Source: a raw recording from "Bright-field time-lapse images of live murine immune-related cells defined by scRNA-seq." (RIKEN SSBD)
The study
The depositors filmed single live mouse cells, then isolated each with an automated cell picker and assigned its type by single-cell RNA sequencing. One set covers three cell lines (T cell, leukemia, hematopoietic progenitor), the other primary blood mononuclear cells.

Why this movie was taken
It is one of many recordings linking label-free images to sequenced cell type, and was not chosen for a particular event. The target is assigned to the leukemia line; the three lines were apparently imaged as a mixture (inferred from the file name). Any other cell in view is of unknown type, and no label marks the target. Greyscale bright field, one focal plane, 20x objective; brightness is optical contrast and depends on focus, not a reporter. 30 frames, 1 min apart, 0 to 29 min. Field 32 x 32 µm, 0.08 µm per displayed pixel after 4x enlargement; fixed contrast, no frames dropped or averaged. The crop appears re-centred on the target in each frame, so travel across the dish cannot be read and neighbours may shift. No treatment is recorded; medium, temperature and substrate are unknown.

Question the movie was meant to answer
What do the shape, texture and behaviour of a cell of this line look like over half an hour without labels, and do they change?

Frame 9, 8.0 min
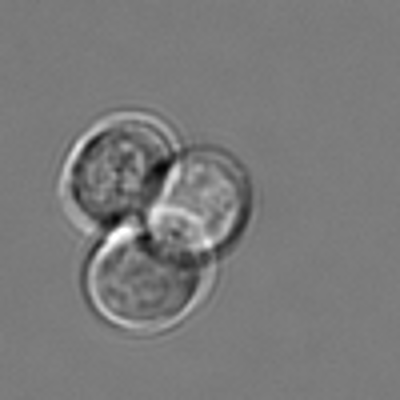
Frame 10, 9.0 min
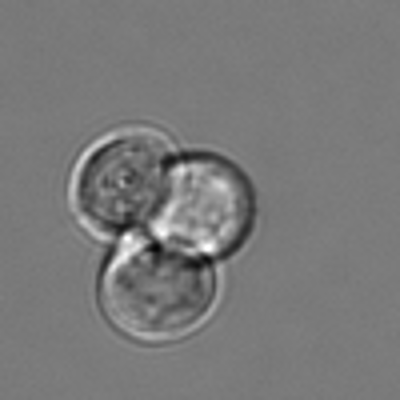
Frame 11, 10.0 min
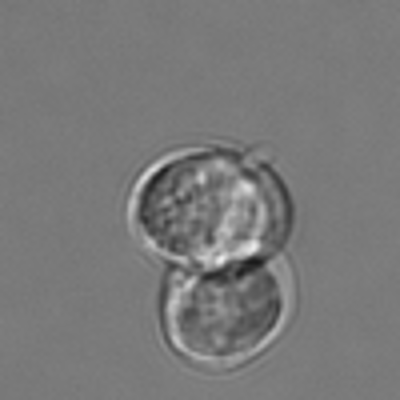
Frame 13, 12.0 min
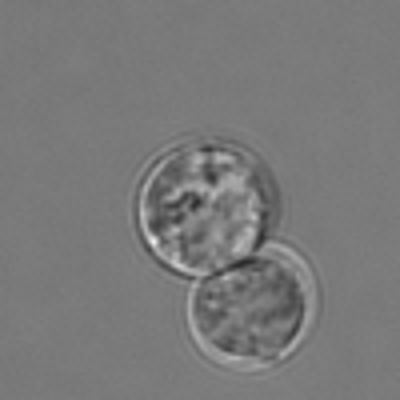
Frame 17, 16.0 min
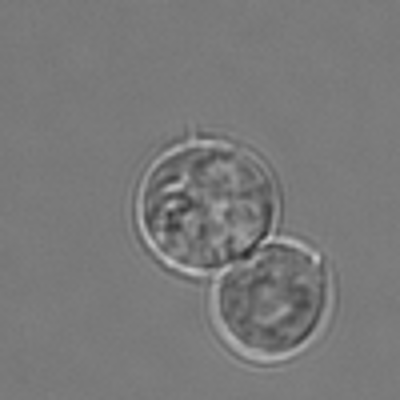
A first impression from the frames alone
A body as large as its neighbour disappears into it within about three minutes and does not reappear. Seen: the middle body's outer edge draws in at 10 min, only a bright inner zone marks it at 11 min, and by 12 to 16 min one nearly even rim encloses everything. Established: leukocytes can withdraw large lobes by cortical contraction. A late furrow can regress to leave a binucleate cell, and cells can engulf or enter one another. Inference: lobe withdrawal is the simplest reading. The two bodies kept distinct rims and textures at 4 and 8 to 9 min, so furrow regression, cell-in-cell entry or stable stacking remain real alternatives. Any of these would be notable in an unperturbed leukemia-line recording.

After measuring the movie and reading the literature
Two touching bodies become one round cell
Once, in one of six label-free movies of mouse blood-cell lines, two rounded bodies that looked like separate cells became one round outline within about four minutes; one cell pulling in a very large lobe fits best, but no test of nuclei or membranes exists to prove it.

The tests that would settle this, counting nuclei, tracing one membrane and focusing through the cell, cannot be run on these images. What follows is one event in one movie, with its best reading.

White blood cells and their leukemic relatives squeeze cytoplasm through constrictions of a contractile cortex, so one deeply constricted cell can look like two. At 9 min three bodies touch: a granular upper-left body, a bright out-of-focus middle body and a smooth lower one. At 10 min the middle body is a bright zone and a crescent, at 12 min a faint remnant, and from 13 min there is one round cell beside the lower one until the end. The first reader's description holds. No frames repeat and the background is constant.

The merged outline, about 82 um2, is wider than either body before it (45 and 54 um2), so simple stacking is unlikely. A single focal plane with 0.32 um raw pixels could still hide a thin partition or a flattened second cell. The merged cell, about 10.1 um across, is no larger than the three other leukemia-line cells when round (10.5 to 11.9 um). As spheres, the two bodies sum to 527 um3 and the merged cell to 562.

Earlier, the middle body's area nearly halves within a minute and its tail comes to lie within the granular body's outline. Hand outlines give anticorrelated areas (r = -0.73). Three results go against a simple exchange: a more automatic split gives only about -0.4, not significant; the lower body is as strongly anticorrelated; and the upper pair's summed volume falls from 652 to 441 um3 while the lower body's rises. The middle body also has a full rim at 4 to 5 min. Coarse texture stays on the granular side after merging, but I measured no control for that.

No other movie of five shows near-equal bodies merging. Two of three other leukemia movies show large protrusions withdrawn in minutes, with area falls of 31% and 37%; focus changes inflate these, and the third fell 25% without a large lobe.

Withdrawal of a very large lobe is the best fit, about 60%; its contractile cause is untested. Re-joining of sister cells, about 17%, is the most interesting survivor. My test for an engulfed cell failed and says nothing.

The crop centres on different bodies over time, so which body was the sequenced target in the first ten minutes is unclear. The record does not discuss the event and I found no source paper. The nearest paper I opened, PMC9763939, shows polarised leukemic cells with lively protrusions; only the lobe's size would be new here.

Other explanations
Furrow regression or re-joining of sister cells through an open bridge, about 17%. For: two similar-sized bodies, complete M rim at 4-5 min, sum roughly kept. Against: different textures, large swings of M, no mitotic stage seen, merged cell smaller than all three leukemia-line medians. Not excluded: nuclei cannot be counted.
Cell-in-cell entry, about 9%. For: arc inside the outline at 10-11 min. Against: done in about 4 min, no lasting inner rim by eye. The inner-circle search failed its positive frames, so it neither supports nor excludes this.
Stable stacking of two cells, about 8%. For: one focal plane, M at another height, arc at 10-11 min. Against: the disc (about 82 um2) is wider than either body (45, 54 um2) with one rim for 16 min; needs flattening.
Fusion of unrelated cells, about 4%: U and M would each be smaller than any single cell measured in the five other movies; unknown lines keep it open.
Artefact or M leaving the crop, about 2%: M is seen as a shrinking crescent at 10-12 min.

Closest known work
Nearest: PMC9763939 (opened, passages): live imaging of human B-cell leukemia and lymphoma lines under agarose. Same: polarised leukemic cells with uropods, vesicles gathered at one pole, lines with highly dynamic protrusions oscillating on the spot. Differs: confined, labelled; no near-equal lobe taken back in the passages read. Left as new: only the size of the lobe and its separate-cell look in an unconfined mouse line, from one event.
PMC4328143 (opened, passages): zebrafish progenitors switch reversibly into a balloon-like stable-bleb form by contractility. Differs: embryo cells, LPA or confinement as trigger.
PMC4110400 (opened, passages): disturbed cortex nucleation gives large blebs and unstable shape in cytokinesis; cites Sedzinski 2011, not opened. Differs: perturbed cells in visible mitosis.
PMC9102690 (opened, passages): entosis; inner cell keeps its size at first, in a vacuole, and can survive for hours. Differs: no lasting inner cell seen here.
PMC7817837 (not opened, search abstract only): bleb expansion and retraction.

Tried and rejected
Watershed split: boundaries visibly wrong, discarded (U-M r = -0.56, U-L r = -0.79). Inner-circle search for an engulfed cell: no discrimination (frames 11-12 scored 1.43 and 1.31; single leukemia cell 1.14-1.79), uninformative. Whole-cluster area: first mask too loose; tighter mask does not detect the merge. Sector split kept as counter-evidence: it does not single out U as M's partner. Travel across the dish cannot be tracked because the crop re-centres.

